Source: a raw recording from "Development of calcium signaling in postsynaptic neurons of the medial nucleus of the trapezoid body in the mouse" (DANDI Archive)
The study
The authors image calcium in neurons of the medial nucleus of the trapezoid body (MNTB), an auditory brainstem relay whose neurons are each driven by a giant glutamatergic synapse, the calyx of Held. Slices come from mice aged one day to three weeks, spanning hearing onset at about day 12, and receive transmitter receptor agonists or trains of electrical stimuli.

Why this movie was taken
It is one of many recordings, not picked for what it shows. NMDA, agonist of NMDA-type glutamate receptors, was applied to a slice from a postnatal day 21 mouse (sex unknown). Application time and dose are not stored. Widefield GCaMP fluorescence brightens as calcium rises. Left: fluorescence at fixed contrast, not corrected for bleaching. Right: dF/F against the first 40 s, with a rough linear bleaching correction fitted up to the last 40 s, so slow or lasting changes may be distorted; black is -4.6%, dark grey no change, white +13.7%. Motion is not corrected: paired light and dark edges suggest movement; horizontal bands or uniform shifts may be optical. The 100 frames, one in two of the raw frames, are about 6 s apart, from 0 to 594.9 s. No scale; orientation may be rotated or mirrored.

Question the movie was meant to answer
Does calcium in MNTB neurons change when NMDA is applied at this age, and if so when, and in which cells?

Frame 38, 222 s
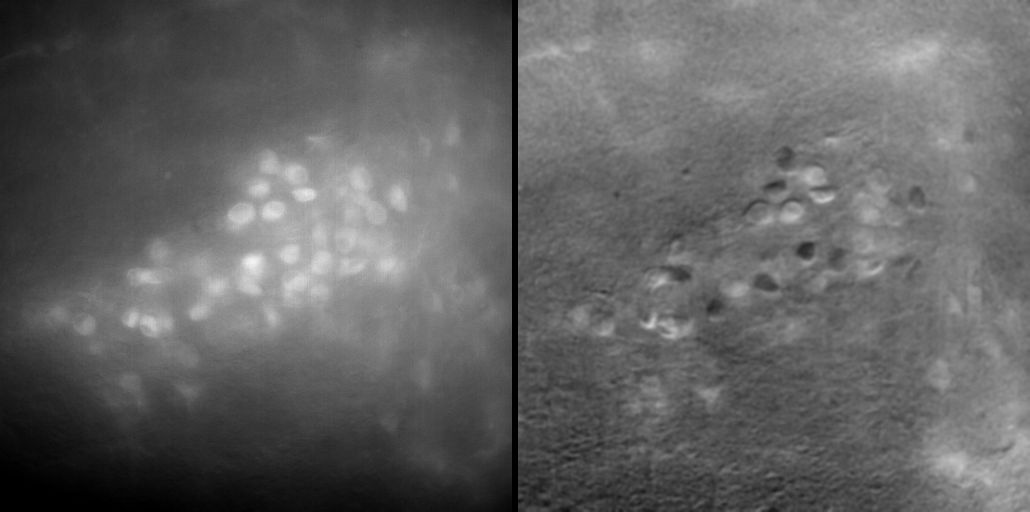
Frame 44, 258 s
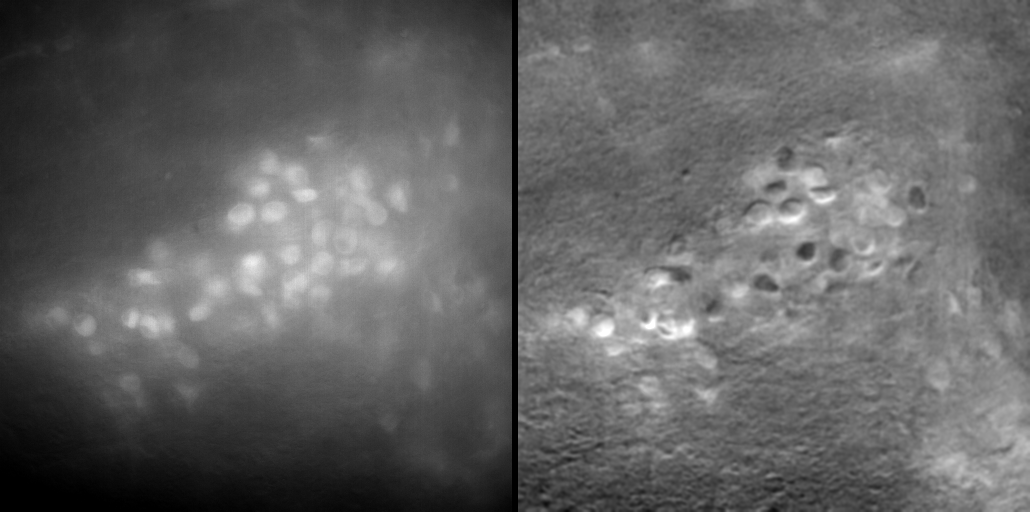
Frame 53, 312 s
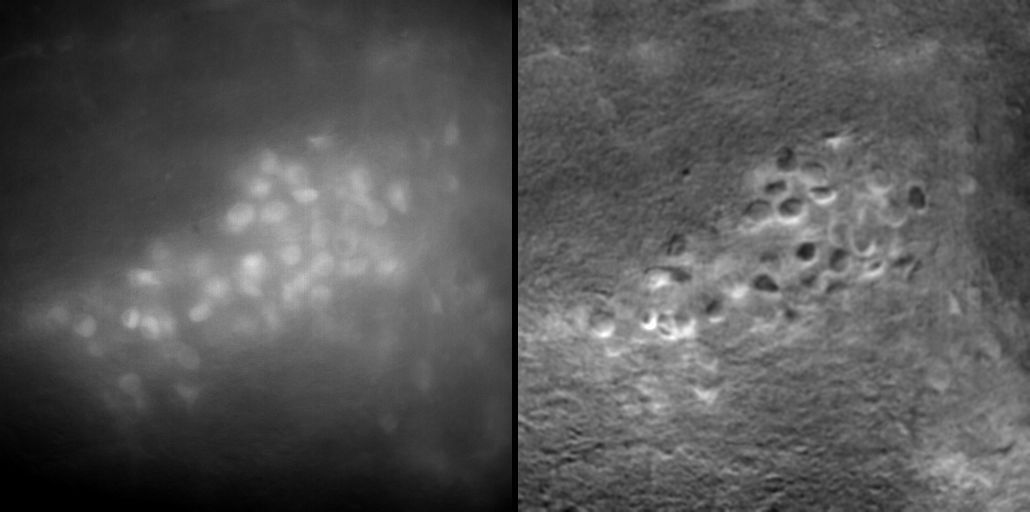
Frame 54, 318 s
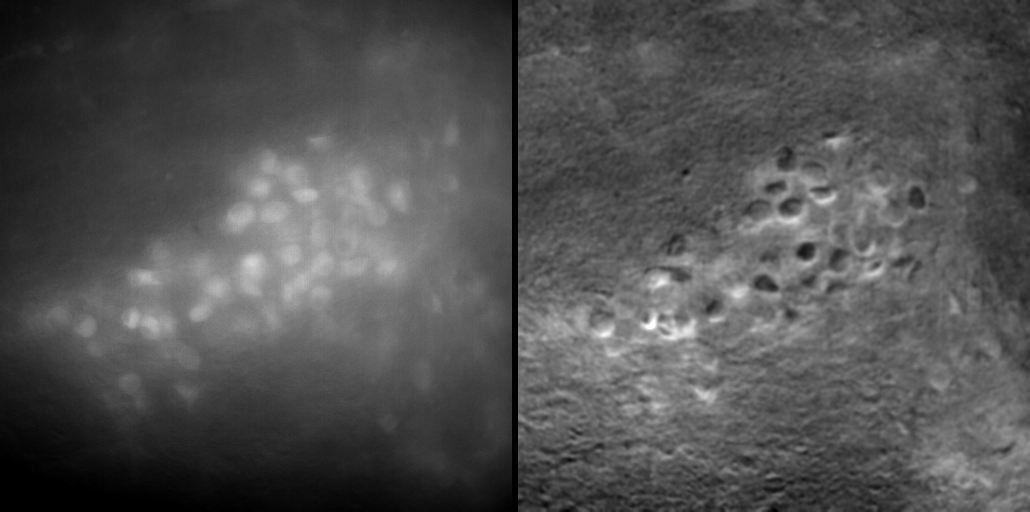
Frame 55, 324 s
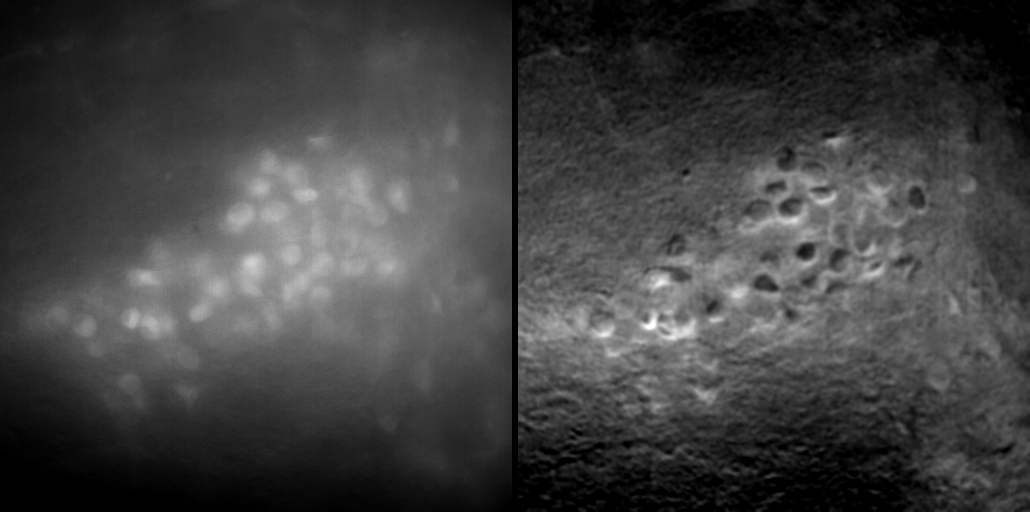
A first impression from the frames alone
A late, regional calcium rise at the narrow end while the far-flank glow is already fading. Seen: by about 168-186 s the diffuse rise is strongest along the far flank and far corner. By 252-270 s that glow is weaker, while several narrow-end somata, hazy cells outside them and the tissue between brighten together. Whole somata turn pale, and one gains about 5% on its surroundings. Some cells near this end began by 168 s, so a single drug front does not fit simply. Inference: this may be a second, locally recruited episode, for example a regional depolarization that relieves magnesium block, local transmitter release, or potassium build-up after the first response. Slow drug penetration into deeper tissue remains possible. Slice slide exaggerates the crescents but does not readily explain whole-soma filling.

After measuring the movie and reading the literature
NMDA calcium rise reaches one end late
When NMDA was washed onto this three-week-old brainstem slice, calcium rose first around the edge and one side of the auditory nucleus and about 50 seconds later at its narrow end; the cause is untested, and uneven drug arrival is as good a guess as any second local event.

The cause of the late rise is untested: this slice has no delivery dye, blocker, reversed flow or stored drug time. What can be shown is an order of events, in one P21 slice.

MNTB neurons here respond to NMDA, but not together. Tissue on the far flank rises from about 160 s, peaks near 185 s and is already falling while the narrow end still brightens. Narrow-end tissue is up 1.5% at 186 s and 7.0% at 270 s, against a pre-drug scatter of 0.16%. Within the nucleus 20 of 31 objects show a step; it comes after 210 s in 8 of 9 at the narrow end and 2 of 11 elsewhere (p=0.006; 0.006-0.055 across boundaries and thresholds). The same detector fires in 0 of 49 objects in a later drug-free-looking window. The reader's observation stands, and the order survives without registration and with either gamma.

The reading as a local second episode is only partly right. The 249-261 s surge covers the nucleus: 10 of 11 narrow-end and 17 of 20 other nuclear objects accelerate, but also 7 of 18 outside, and after ring subtraction only 5, 5 and 3 do. It is mostly diffuse light, from deeper cells, neuropil or an optical change. All nuclear strips then fall from about 270 s.

Nor is it a simple sweep. Along the oblique nuclear axis half-rise times fall from 225 to 174 s, but in horizontal bands only the bottom one runs right to left; the middle is humped and the top reversed. The late zone is the lower left. Both P14 slices show the left last in 3 of 3 bands, by about 57 and 16 s, yet their soma steps show no such order. P7 has a small opposite lag. In the other P21 movies 0 of 9 and 0 of 11 cells respond, so there is no replicate at this age.

My best guess is uneven drug arrival plus cell-specific thresholds; slow and variable equilibration in slices is known (PMC4045546). A front alone fails, since neighbours differ by tens of seconds and the narrow end rises twice, so local recruitment remains possible.

Widefield light sums over depth, so halo and deeper cells could create the diffuse part; binning and skipping frames limit timing to about 6 s but cannot create a 50 s lag. Bleach correction affects sizes more than order.

The source paper averages 8-12 cells and calls P21 responses nearly absent (2.7%); no text I read maps onset, and its figures could not be seen. I withdraw the idea that averaging hides the P21 peak: corrected, it makes no real difference.

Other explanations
(1) Secondary recruitment by depolarisation, potassium or released transmitter, about 25%. For: two-phase strips, abrupt steps, nucleus-shaped surge. Against: surge mostly lost on ring subtraction (5 of 31 nuclear objects at least at the narrow end and 5 elsewhere, i.e. 10 of 31); no soma order in P14; no blocker data.
(2) Position-dependent physiology (tonotopic axis, receptor level), about 12%. For: left last in three movies. Against: slice side and orientation unrecorded; P7 reversed; top band of this movie reversed.
(3) Motion, focus, bleaching or banding as the whole cause, about 6%. For: drift grows from about 174 s, upper-cluster sharpness falls, absolute sizes depend on trend extrapolation. Against: order survives registration, both gammas, non-soma tissue and local differencing; no late-window step in 49 objects. Motion explains many crescents.
(4) Swelling or intrinsic optical change as main cause, about 7%. For: drift begins with the response, surge is diffuse. Against: single cells step at different times.

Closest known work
Nearest: PMC13679670 (opened, parts): same dataset and agonist; size and area by age, averaged over cells. Left as new: the order of recruitment within one P21 slice.
PMC4045546 (opened, passages): slow, variable equilibration of two anaesthetics and magnesium in 400 um cortical slices; same idea of delivery lag, but other drugs, far longer times and no spatial map.
PMC5784157 (opened, passages): slow calcium-associated wave in hippocampus, 1-7 mm/s, independent of NMDA receptors; much faster, different cause.
PMC12867824, PMC9410770, PMC13314488 (abstract openings only): spreading depolarisation in slices; tonotopic maturation of MNTB spikes. None was seen to describe this.

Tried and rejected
- A strictly local second episode: rejected as stated; the 249-261 s rise spans the nucleus.
- A simple right-to-left front in this movie: fails in 2 of 3 bands.
- My earlier claim that averaging cells recruited at different times lowers the P21 peak: withdrawn. With trend correction the peak of the mean is 9.29% and the mean of peaks 9.43%, no real difference; without correction 0.33% and 1.54%, where bleaching dominates.
- Motion, focus or gamma as full cause.
- Soma step gradient in P14 movies: not found.
- First detrending map failed with an error and was replaced.
- Ten literature searches.

